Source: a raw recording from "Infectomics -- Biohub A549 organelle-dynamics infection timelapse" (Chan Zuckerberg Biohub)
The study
Live A549 human lung adenocarcinoma cells carrying a fluorescent organelle reporter and a viral-infection sensor are filmed on a combined label-free and light-sheet microscope, either uninfected or infected with Zika or dengue virus (MOI 5), to follow organelles over time.

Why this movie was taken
It is one of 12 uninfected control fields (well B4; no virus or vehicle added), for comparison with infected wells. Top panel: fluorescence, green = G3BP1 (cytosolic; gathers in stress granules), magenta = mCherry infection sensor. From general knowledge, not the record, such sensors are anchored in the endoplasmic reticulum and move into the nucleus once cut by the viral protease. Bottom panel: label-free phase of the same field, one plane. 22 frames, 27.8 min apart, from 5 h to 14.73 h after the other wells were infected (taking the archive's time as that of the first frame); 0.190 µm per pixel. Fluorescence is a projection that may not span the whole cell depth, shown at gamma 0.7; the brightest parts can saturate. Bleaching, drift and focus are uncorrected. Fields of one well may overlap. The recording was not chosen for any event.

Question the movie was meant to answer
Without virus, how are G3BP1 and the sensor distributed in the cells, and do these distributions, or the cells' shape, position or number, change over the recording?

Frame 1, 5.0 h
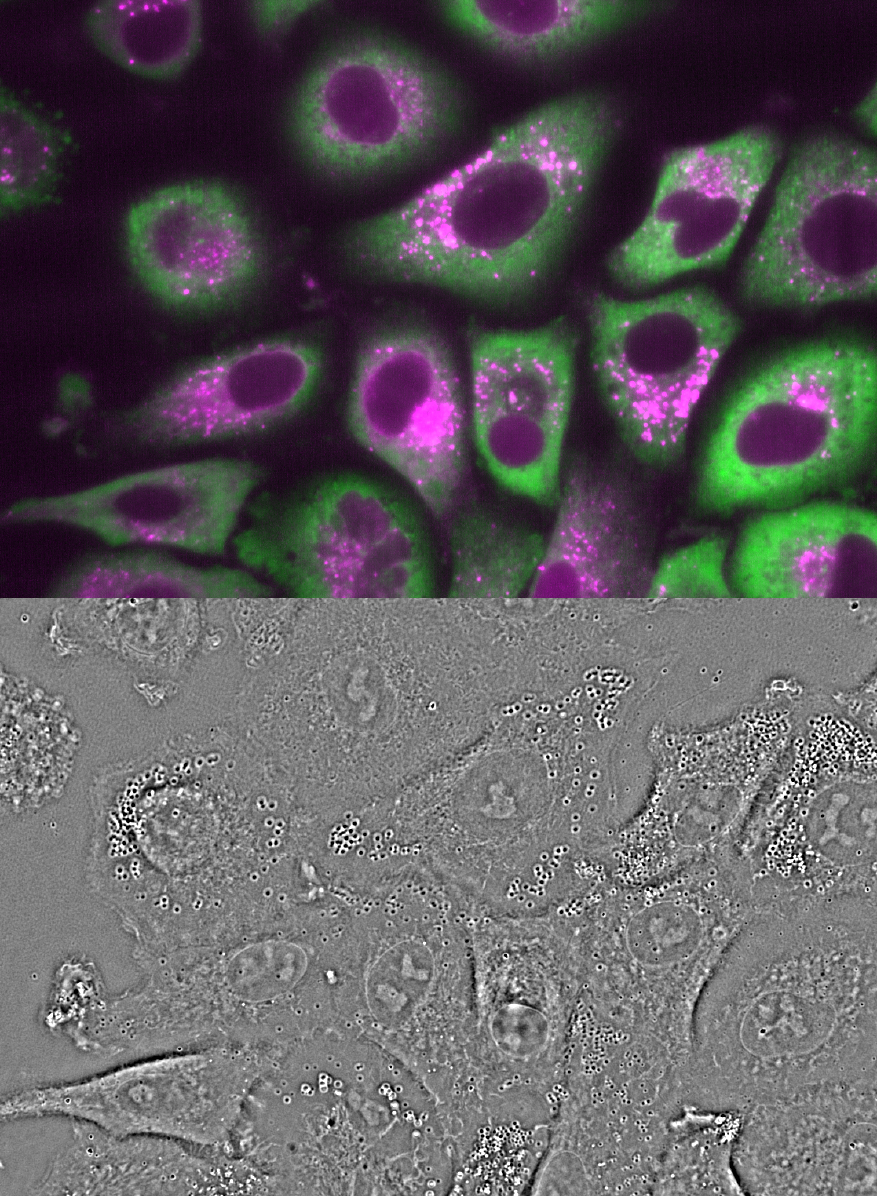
These A549 cells are lung adenocarcinoma epithelial cells growing as a loose, subconfluent sheet, and in this uninfected well they set the baseline for what virus might change. G3BP1 is an RNA-binding protein that stays dissolved in the cytosol while translation runs normally. When stress stalls translation, it condenses with the released mRNAs into stress granules. The sensor is probably tethered to the ER and should reach the nucleus only if a viral protease cuts it, so here it tests for leakage or false signals.

The cells look largely unstressed: G3BP1 fills the cytoplasm smoothly and is kept out of the nuclei, with no clear stress granules, though its level varies from cell to cell. The sensor gathers in puncta beside the nucleus, while the nuclei carry only a faint, even signal. The puncta may be lysosomes holding acid-resistant mCherry, or aggregated sensor; they do not indicate infection.

In phase, most cells are flat with distinct nucleoli, and several hold clusters of refractile droplets, probably lipid droplets or lamellar bodies. The population is not uniform: one nucleus is deeply notched, another appears multilobed, and one cell has a round compartment beside its nucleus. A rounded, granular cell at the sheet's edge may be dying.

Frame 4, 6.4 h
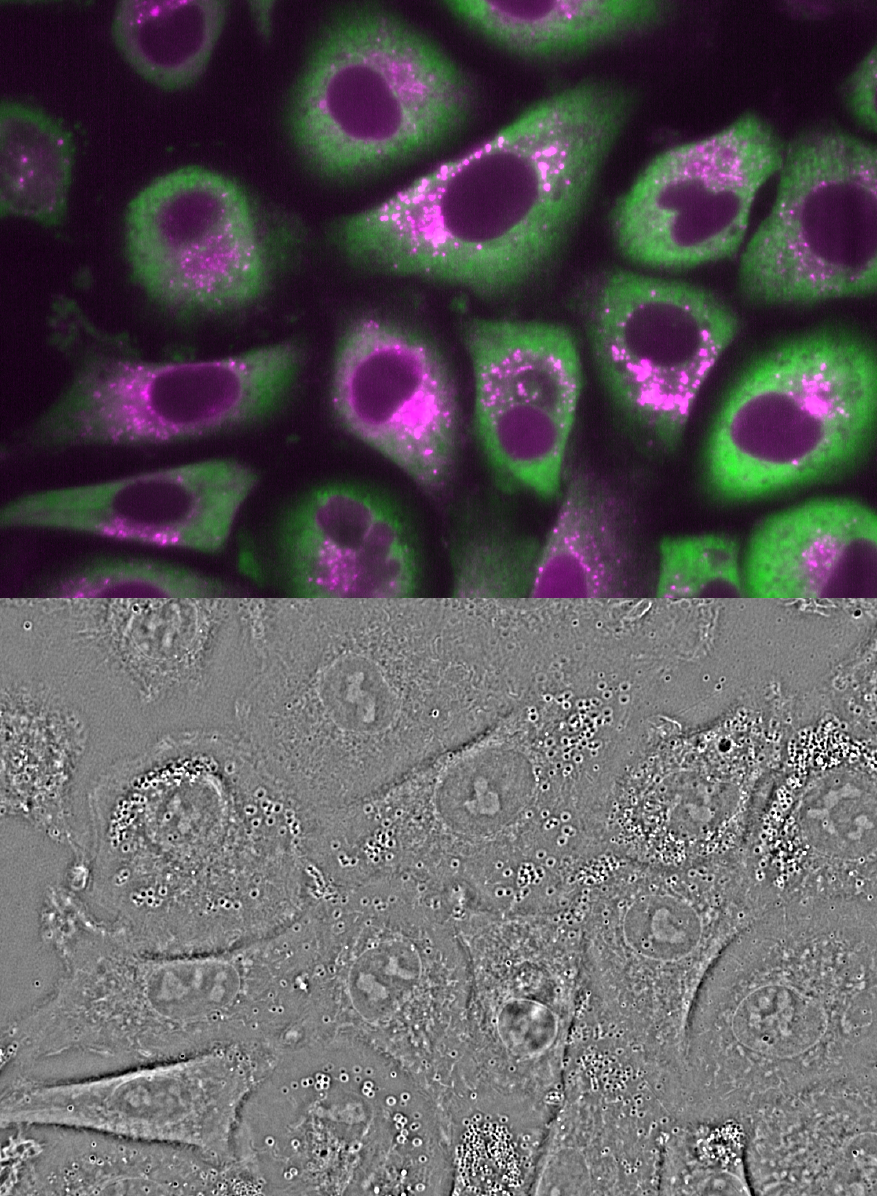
The sheet is unstressed and motile. At its open edge, the elongated cell crawls into free space: its nucleus advances roughly 13 µm and turns while a thin lamella spreads ahead, much farther than its neighbours' nuclei shift. Its sensor puncta lie mostly on the leading side of the nucleus, perhaps because they cluster around a forward-placed centrosome.

The rounded, granular cell I suspected of dying has instead flattened, with a smoother outline, and now extends a process. That fits a cell respreading after blebbing or perhaps division, although I saw no mitosis. The cell with the notched nucleus rounds its outline as its corners retract and its droplets spread more evenly around the nucleus, while the notch itself persists.

Inside the cells, puncta regroup beside nuclei, as expected for vesicles moving on microtubules, which favours lysosomes over fixed aggregates without proving it. G3BP1 stays diffuse through this shape change, and no nucleus clearly gains sensor, so movement alone triggers neither readout.

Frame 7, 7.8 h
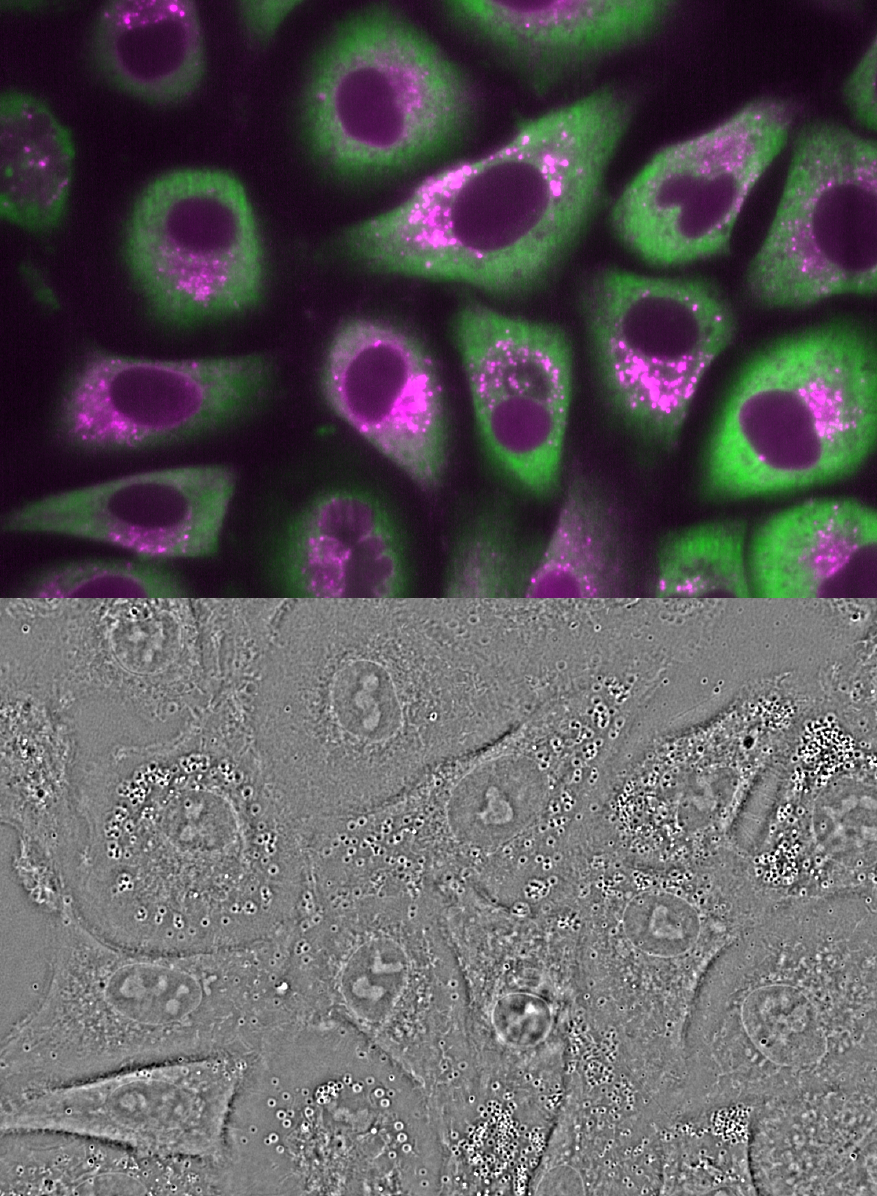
The sheet stays unstressed while its cells keep remodelling. The edge cell continues crawling into free space, but its nucleus advances only about 8 µm, less than before. Its sensor puncta still lead the nucleus and now pack closer to it, consistent with vesicles drawn toward a forward centrosome.

The cell with the notched nucleus reverses its earlier rounding: it draws out a tapered end and its thick body separates further from its neighbour. The notch survives both shapes, so it is probably a lasting feature of the nucleus rather than a passing squeeze. In the isolated droplet-rich cell, the dense cap of droplets loosens and the droplets form a more even ring around the nucleus, perhaps as the cell flattens. In the cell with the multilobed nucleus, puncta sit among the lobes, as if around a central microtubule-organising site.

G3BP1 forms no clear granules and no nucleus gains sensor, including that of the compartment-bearing cell, which is slightly brighter than most but steady. I see no division or death.

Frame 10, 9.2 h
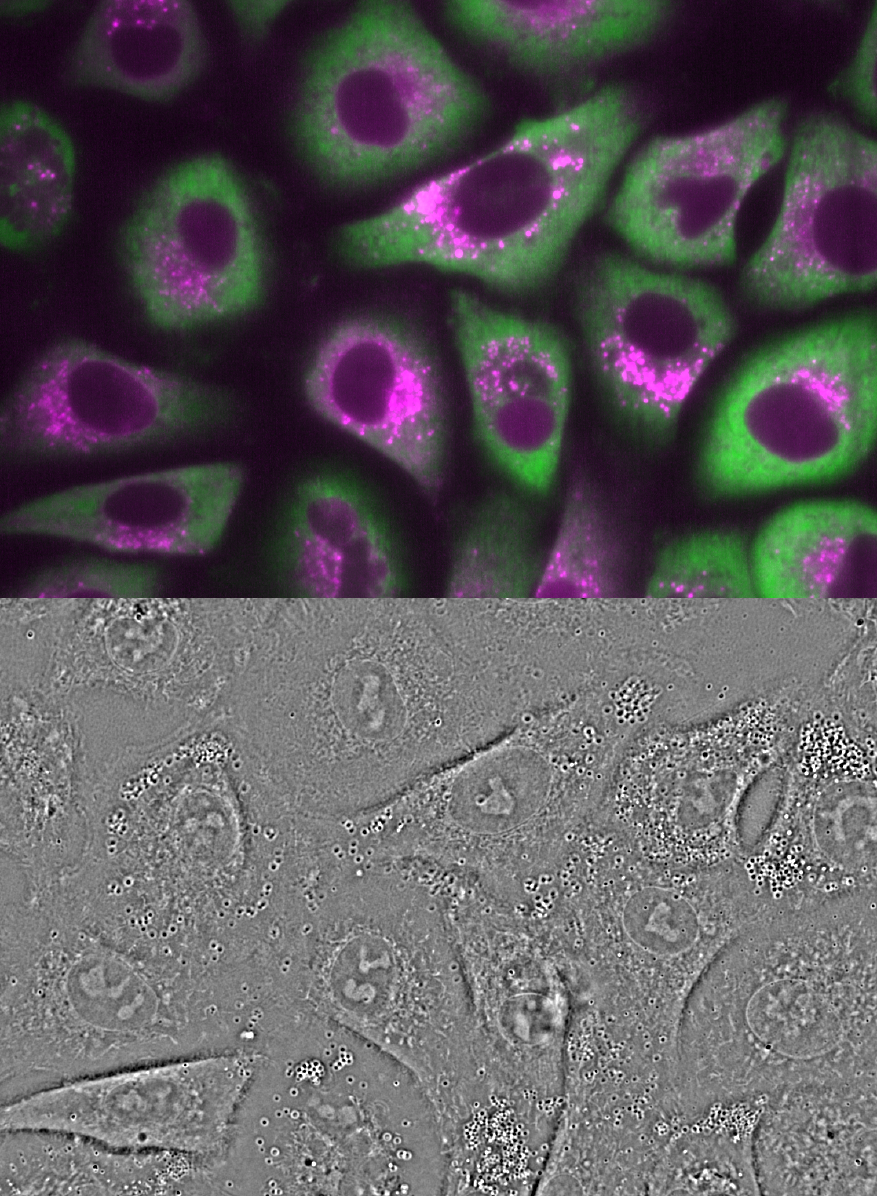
The unstressed sheet keeps crawling and reshaping. The edge cell's nucleus advances about 8-9 µm, much as in the last interval, so the migration persists. Its sensor puncta fan out ahead of the nucleus and its trailing G3BP1-rich cytoplasm fades, perhaps because the tail thins.

The isolated droplet-rich cell tapers on the side opposite its puncta, and its droplets, still ringing most of the cell, are densest at the tapering end. Its nucleus turns mostly by 8.7 h while the puncta loosen and swing to its flank. The nucleus and vesicles probably follow cytoskeletal rearrangement as the cell polarises.

In the multilobed cell, the lobes rearrange from a rosette into a chain with puncta along one side, so my central organising site now looks less likely to be a fixed arrangement. The notched nucleus also changes shape, yet keeps its indentation.

G3BP1 still forms no clear granules and no nucleus clearly gains sensor, including that of the compartment-bearing cell, whose phase contrast alone changes, possibly through thickness or focus. I see no division or death.

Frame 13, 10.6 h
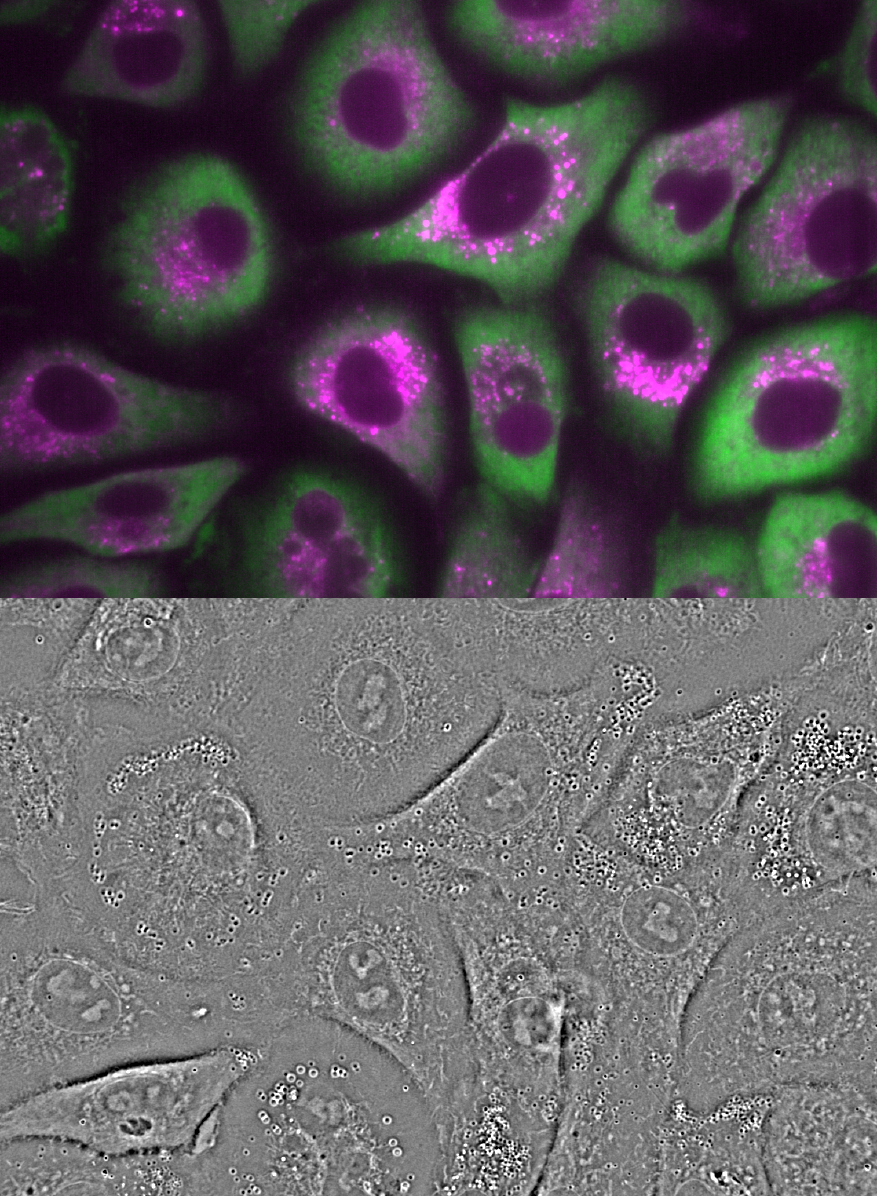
The sheet remains unstressed, and the clearest change is that a gap between neighbours closes. The notched cell and its droplet-rich neighbour keep a lens-shaped opening between them until 9.6 h, then bring their edges together, leaving only a narrow seam by 10.6 h. They probably spread toward each other, though whether adherens junctions form cannot be judged. The notch persists as the cell's droplets shift to one side.

The isolated droplet-rich cell spreads sideways, although its tapered end persists. Its nucleus becomes eccentric, puncta occupy the cell centre, and droplets line a peripheral arc beyond radially streaked cytoplasm, probably organised by microtubules radiating from a central centrosome. The edge cell's nucleus advances another 6-7 µm, closing on its leading puncta.

The multilobed cell gathers its lobes around puncta again, so that arrangement looks recurrent but dynamic. G3BP1 stays diffuse and no nucleus fills with sensor; I see no division or death.

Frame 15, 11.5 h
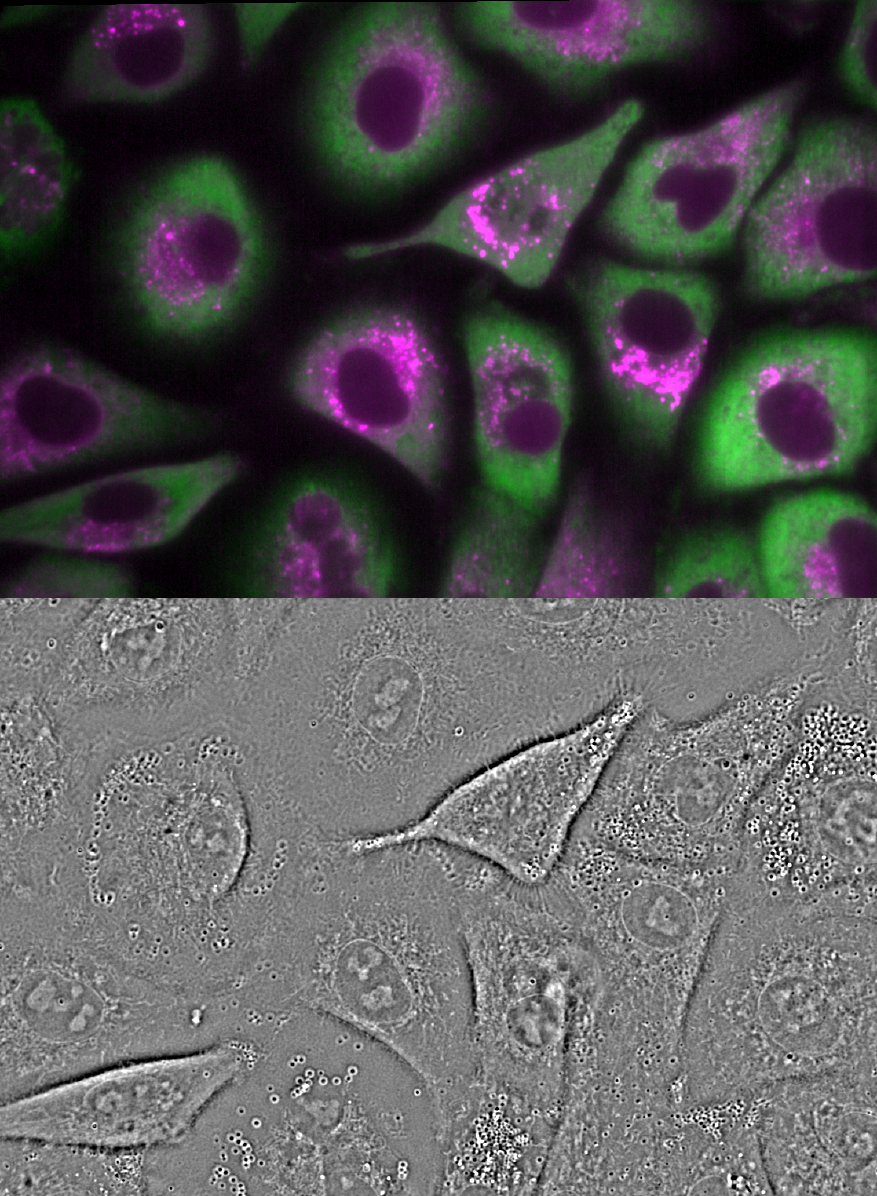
The large central cell appears to enter mitosis, the first probable division in this sheet. At 11.0 h it is still spread, with a G3BP1-free nucleus. By 11.5 h it has contracted into a thick body with drawn-out corners, leaving fine fibres at its margins that are probably retraction fibres still attached to the substrate. The nuclear outline and nucleoli are gone, and G3BP1 pervades the former nuclear area, as expected after nuclear envelope breakdown. Darker patches there may be condensed chromosomes excluding G3BP1, but no metaphase plate is resolved. This would fit prometaphase. A dying cell could also contract, but I see no blebbing or fragmentation.

The sensor puncta remain distinct and mostly ring the central region, so the vesicles persist. The faint nuclear sensor loses its boundary, presumably by mixing with the cytoplasm once the envelope opens, since no viral protease should be present in this well.

G3BP1 forms no clear granules despite this abrupt reshaping. Neighbouring cells keep intact nuclei and shift only modestly, including the cell with the notched nucleus, which keeps its indentation.

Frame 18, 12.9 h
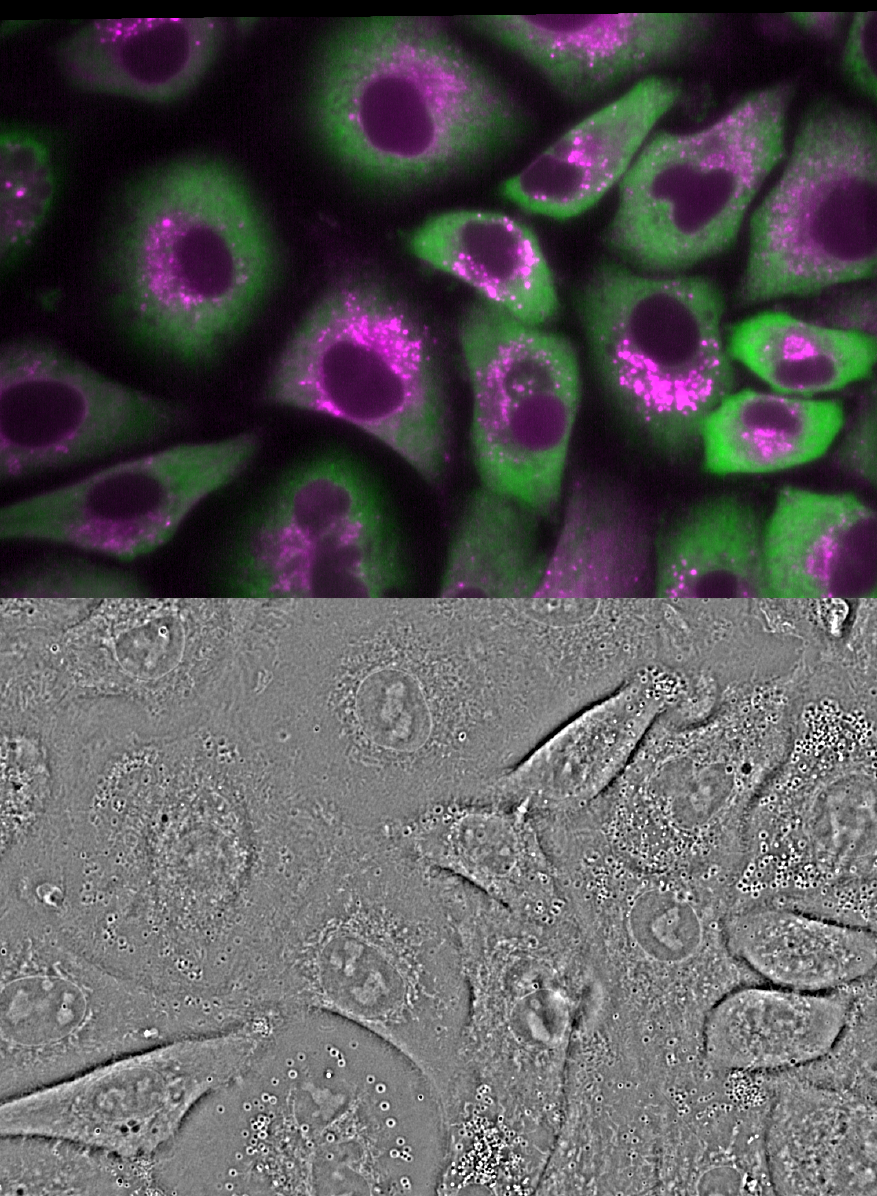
Two cells complete division, confirming that the central cell's contraction was mitosis rather than death. By 11.9 h it has a cleavage furrow. By 12.4 h its daughters meet only at a narrow tip and have nuclei that exclude G3BP1 again, and by 12.9 h they are spreading. The G3BP1-rich neighbour, whose nucleus was still intact at 11.5 h, has rounded and lost its nuclear boundary by 11.9 h. Its puncta form two clusters, probably at the spindle poles, flanking dark patches that may be chromosomes.

Its daughters bleb violently at 12.4 h yet are smooth, with nuclei, by 12.9 h. Such blebbing probably reflects cortical contractility and pressure at mitotic exit, and makes division a plausible explanation for the early rounded cell, though no sister was seen there.

Both daughters of each cell inherit sensor puncta. In three of the four these lie almost wholly on the nuclear side facing away from the sister, but in the central cell's other daughter they flank the nucleus on both sides. The rebuilt nuclei stay sensor-poor, and G3BP1 forms no clear granules; its brightness in the compact daughters may partly reflect thickness.

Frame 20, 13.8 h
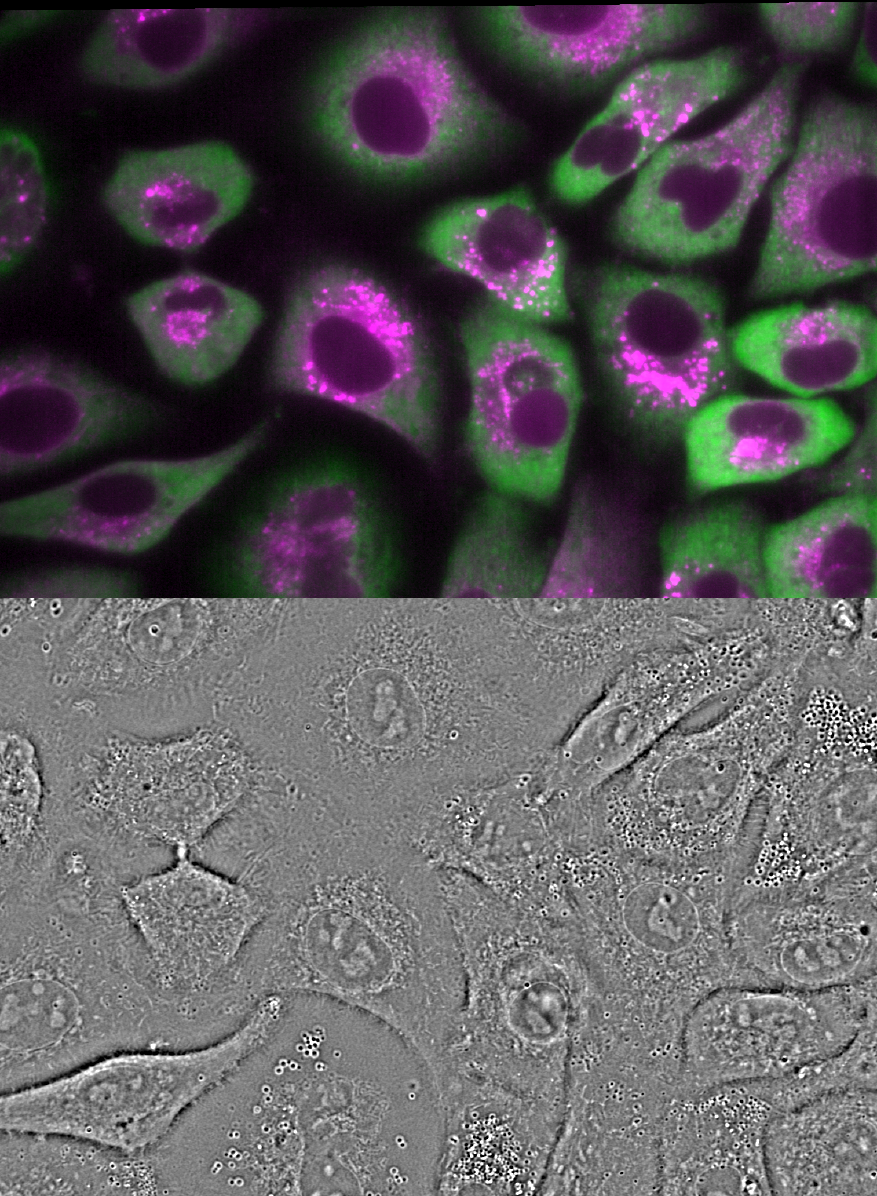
A third cell divides. The isolated droplet-rich cell, still spread at 12.9 h but with indistinct nucleoli, perhaps in prophase, is round by 13.3 h and held by radiating retraction fibres. A chromosome plate crosses its middle, probably metaphase, while sensor puncta surround the plate, presumably kept out by the spindle. By 13.8 h its daughters have separated across that plate and flattened, joined by a thin bridge with a compact knot, probably the midbody. Their nuclei again exclude G3BP1, so envelopes have reformed. Most of their puncta lie on the far side of each nucleus, with a smaller group on the bridge side.

The earlier daughters return to interphase: the G3BP1-rich pair spreads, and one shows clear nucleoli again. The central cell's upper daughter elongates and its nucleus moves about 12 µm, puncta ahead of it, widening the distance to its sister's nucleus from about 19 to 25 µm. Among those puncta a small compact spot of brighter G3BP1 appears by 13.3 h and persists at 13.8 h. It could be a condensate or locally thicker cytoplasm.

Elsewhere G3BP1 forms no clear granules, even in mitosis, and no rebuilt nucleus fills with sensor, so division alone does not mimic infection here.

